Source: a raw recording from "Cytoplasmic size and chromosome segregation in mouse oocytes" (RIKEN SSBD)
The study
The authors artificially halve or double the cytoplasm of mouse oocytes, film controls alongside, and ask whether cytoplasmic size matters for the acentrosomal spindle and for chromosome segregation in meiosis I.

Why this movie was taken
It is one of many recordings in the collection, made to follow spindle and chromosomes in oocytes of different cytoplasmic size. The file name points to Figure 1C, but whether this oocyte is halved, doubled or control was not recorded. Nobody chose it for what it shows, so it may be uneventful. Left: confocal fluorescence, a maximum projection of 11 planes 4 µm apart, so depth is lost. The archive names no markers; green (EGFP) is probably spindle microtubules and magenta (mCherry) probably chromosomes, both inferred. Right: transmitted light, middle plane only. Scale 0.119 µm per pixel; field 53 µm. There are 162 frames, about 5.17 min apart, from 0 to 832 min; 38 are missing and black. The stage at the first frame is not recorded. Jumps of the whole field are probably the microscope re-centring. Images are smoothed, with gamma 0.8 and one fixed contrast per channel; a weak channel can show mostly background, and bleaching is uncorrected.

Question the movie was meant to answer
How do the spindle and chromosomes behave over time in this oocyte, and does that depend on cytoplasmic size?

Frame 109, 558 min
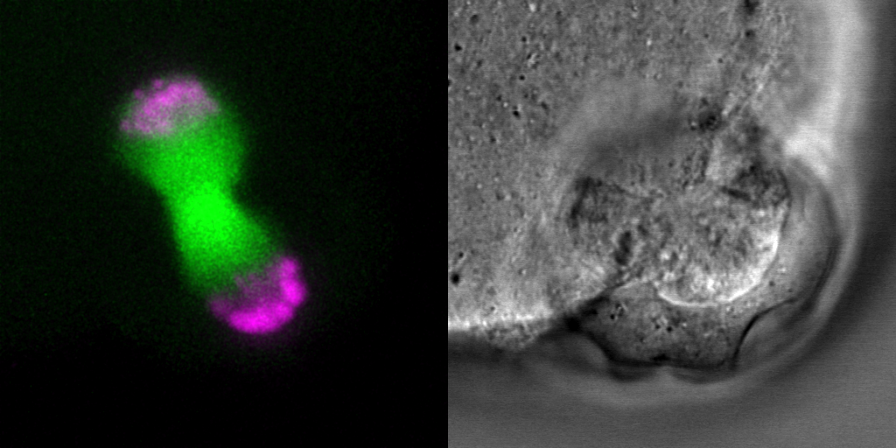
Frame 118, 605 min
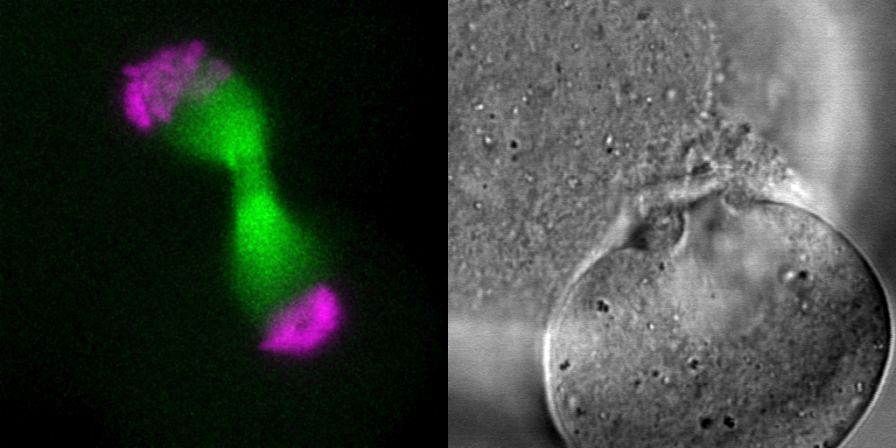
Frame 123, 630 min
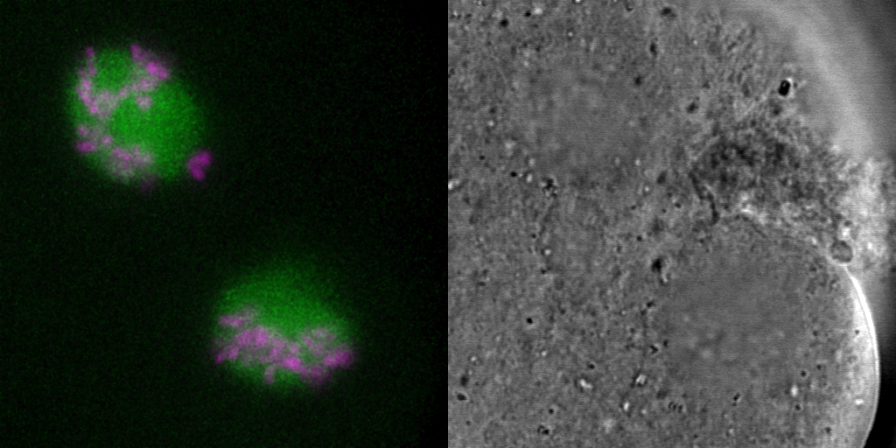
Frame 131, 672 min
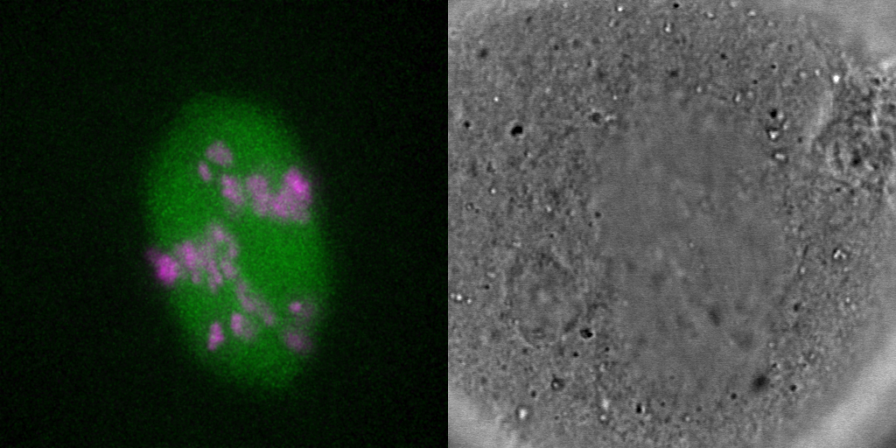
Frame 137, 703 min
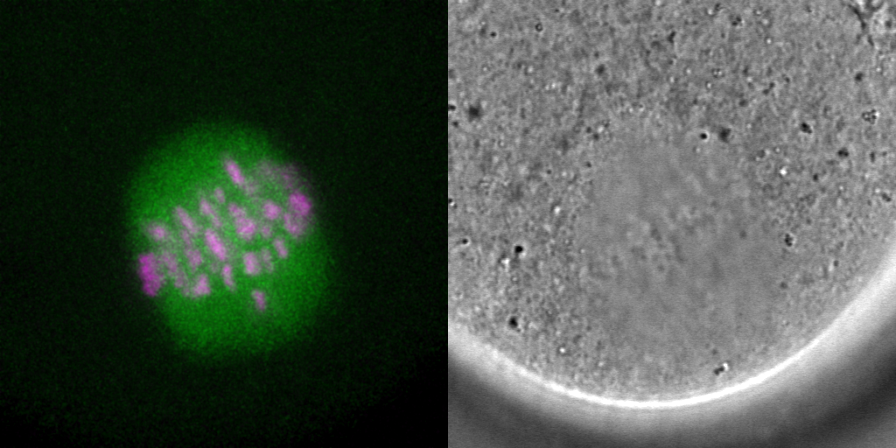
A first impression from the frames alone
Cytoplasm may reopen before the microtubule bridge parts, so the parting would not be abscission. At 605 min the neck is tight and the protrusion has a full round outline. At 615 min the microtubule bridge still nearly connects, thinned to a point and bent. Yet granular cytoplasm already seems continuous between oocyte and protrusion on the inner side, leaving only a rough cleft on the outer side. The bridge parts at 620 min and one cytoplasm holds both chromosome sets by 672 min. Continued thinning while the furrow opens suggests that the microtubules are being disassembled rather than cut by constriction. The failure would then lie in furrow anchoring or midbody maturation rather than in the final cut. The order rests on one transmitted-light plane.

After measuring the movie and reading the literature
Failing polar body swells, then merges back
In one of four filmed mouse egg cells the bud meant to be shed grew larger about 25 minutes before the last spindle fibres joining the two halves parted, and then merged back; whether the neck was already open when it grew could not be tested.

The order proposed by the first reader, cytoplasm reopening before the microtubule bridge parts, could not be established. It needs a membrane marker or cytoplasmic dye in 3D. The available substitute, green signal across the inner side of the furrow, showed no datable opening.

The event is real in 1 of 4 movies. This oocyte goes through anaphase I, pushes out a large lobe with one chromosome set, and takes it back. By 646-672 min both sets share one cytoplasm and then one spindle. The three other oocytes keep a polar body.

At 615 min the inner boundary is missing in transmitted light while a faint bridge remains. That image is weak: one plane, lobe over oocyte, and an abrupt change of view just before. Better evidence is lobe growth. The cytoplasm beyond its chromosomes is 6 um deep until 579 min, 10 at 595, 15 at 600 and 18 at 610 min, with the bridge in place. In the 2 movies where this can be compared, it is at most 7.7 um before parting. I infer that cytoplasm was probably entering through an unsealed neck. Against this, margins there also rise to 9-10 um around parting, and in other2 a wrinkled polar body rounds up without being reabsorbed. I put prior continuity at 60%.

The mechanistic step fails. The bridge thins to a point and parts in 4 of 4 movies, including 3 of 3 successes, at a similar interval after anaphase judged by eye. Thinning therefore cannot place the defect in furrow anchoring or midbody maturation. Nor is parting without abscission unusual: work on normal mouse oocytes infers abscission after the metaphase II spindle forms (PMC10654508). One difference remains: here the chromosome sets move further apart, 29 to 37 um, while in other3 and other4 they draw closer, so stretching may have helped.

Projection: the fluorescence is a maximum projection, so overlap can look like continuity and tilt can change apparent length. It could produce the 615 min appearance and part of the lobe growth, but not the later single spindle. Missing frames limit timing.

The best account is furrow regression in telophase I with roughly ordinary midzone disassembly. Cause is untested; treatment is unrecorded. Failed meiosis I cytokinesis leaving both chromosome sets in one cell is known (PMC4534787). The source abstract does not mention it; the full paper was not available. What is left as new is the timing of lobe growth in a single oocyte.

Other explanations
1. Neck closed until 620 min, then re-fusion. For: bridge waist continuous to 615 min, no dated opening. Against: no inner boundary seen at 615 min, early lobe growth, and abscission is inferred to come later in normal oocytes (PMC10654508). About 15%.
2. Apparent continuity at 615 min is overlap or refocusing. For: lobe over oocyte at 600-605 min; jump f119 to f120. Against: certain fusion later. About 35% for the 615 min appearance; it does not explain the outcome.
3. Lobe growth is rounding or rotation of a fixed volume. For: wrinkled until about 595 min, then smooth; similar rounding in other2 without reabsorption. Against: projected area beyond the chromosomes rises at least fourfold from 574 to 610 min. About 30%.
4. Manipulation of cytoplasm or light damage weakened the furrow. Not testable; treatment is unrecorded. Concerns cause, not order.
5. Bridge cut or stretched at the residual outer cleft: its tips point there and the chromosome sets move further apart. Not excluded, about 25%; the same tapering in 3 of 3 others makes ordinary disassembly simpler.

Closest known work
Nearest opened for the outcome: PMC4534787 (opened), review citing Yang 2010 (not opened): kinase-dead Aurora-C causes meiosis I cytokinesis failure and large polyploid mouse oocytes. Same: one cell keeps both chromosome sets. Differs: perturbed kinase; no bridge or lobe timing in the passages read.

Nearest opened for the bridge: PMC10654508 (opened): CHMP4B and midbody arms persist at metaphase II, so abscission is inferred to follow spindle formation; membrane scission was not examined there. Same: telophase I bridge. Differs: successful divisions.

PMC3072972 (opened): Arp2/3 loss leaves telophase I oocytes that do not complete cytokinesis; arrest, not fusion. PMC12800424 (opened): cytokinesis failure in size-manipulated embryos; mitosis. PMC3878103, PMC7341875, PMC6168559 (opened), PMC10979585 and PMC3179692 (opened; no match for the words sought): no reabsorption found in passages read. PMC7571700: abstract only.

Left as new: only the timing of lobe growth relative to bridge parting, in one oocyte.

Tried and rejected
Circle fits to the lobe edge: unstable (15-30 um), not used. Chromosome clustering split one set in other2; replaced by a fixed-axis measurement, which is less comparable. Waist search in a check picked wrong positions in some frames; a check used instead. Silhouette area confounded by field shifts. Cross-furrow green dip did not date an opening. Lobe-edge thresholds are fixed in display units while contrast is set per movie, so margins between movies are approximate; the change over time within this movie does not depend on that.

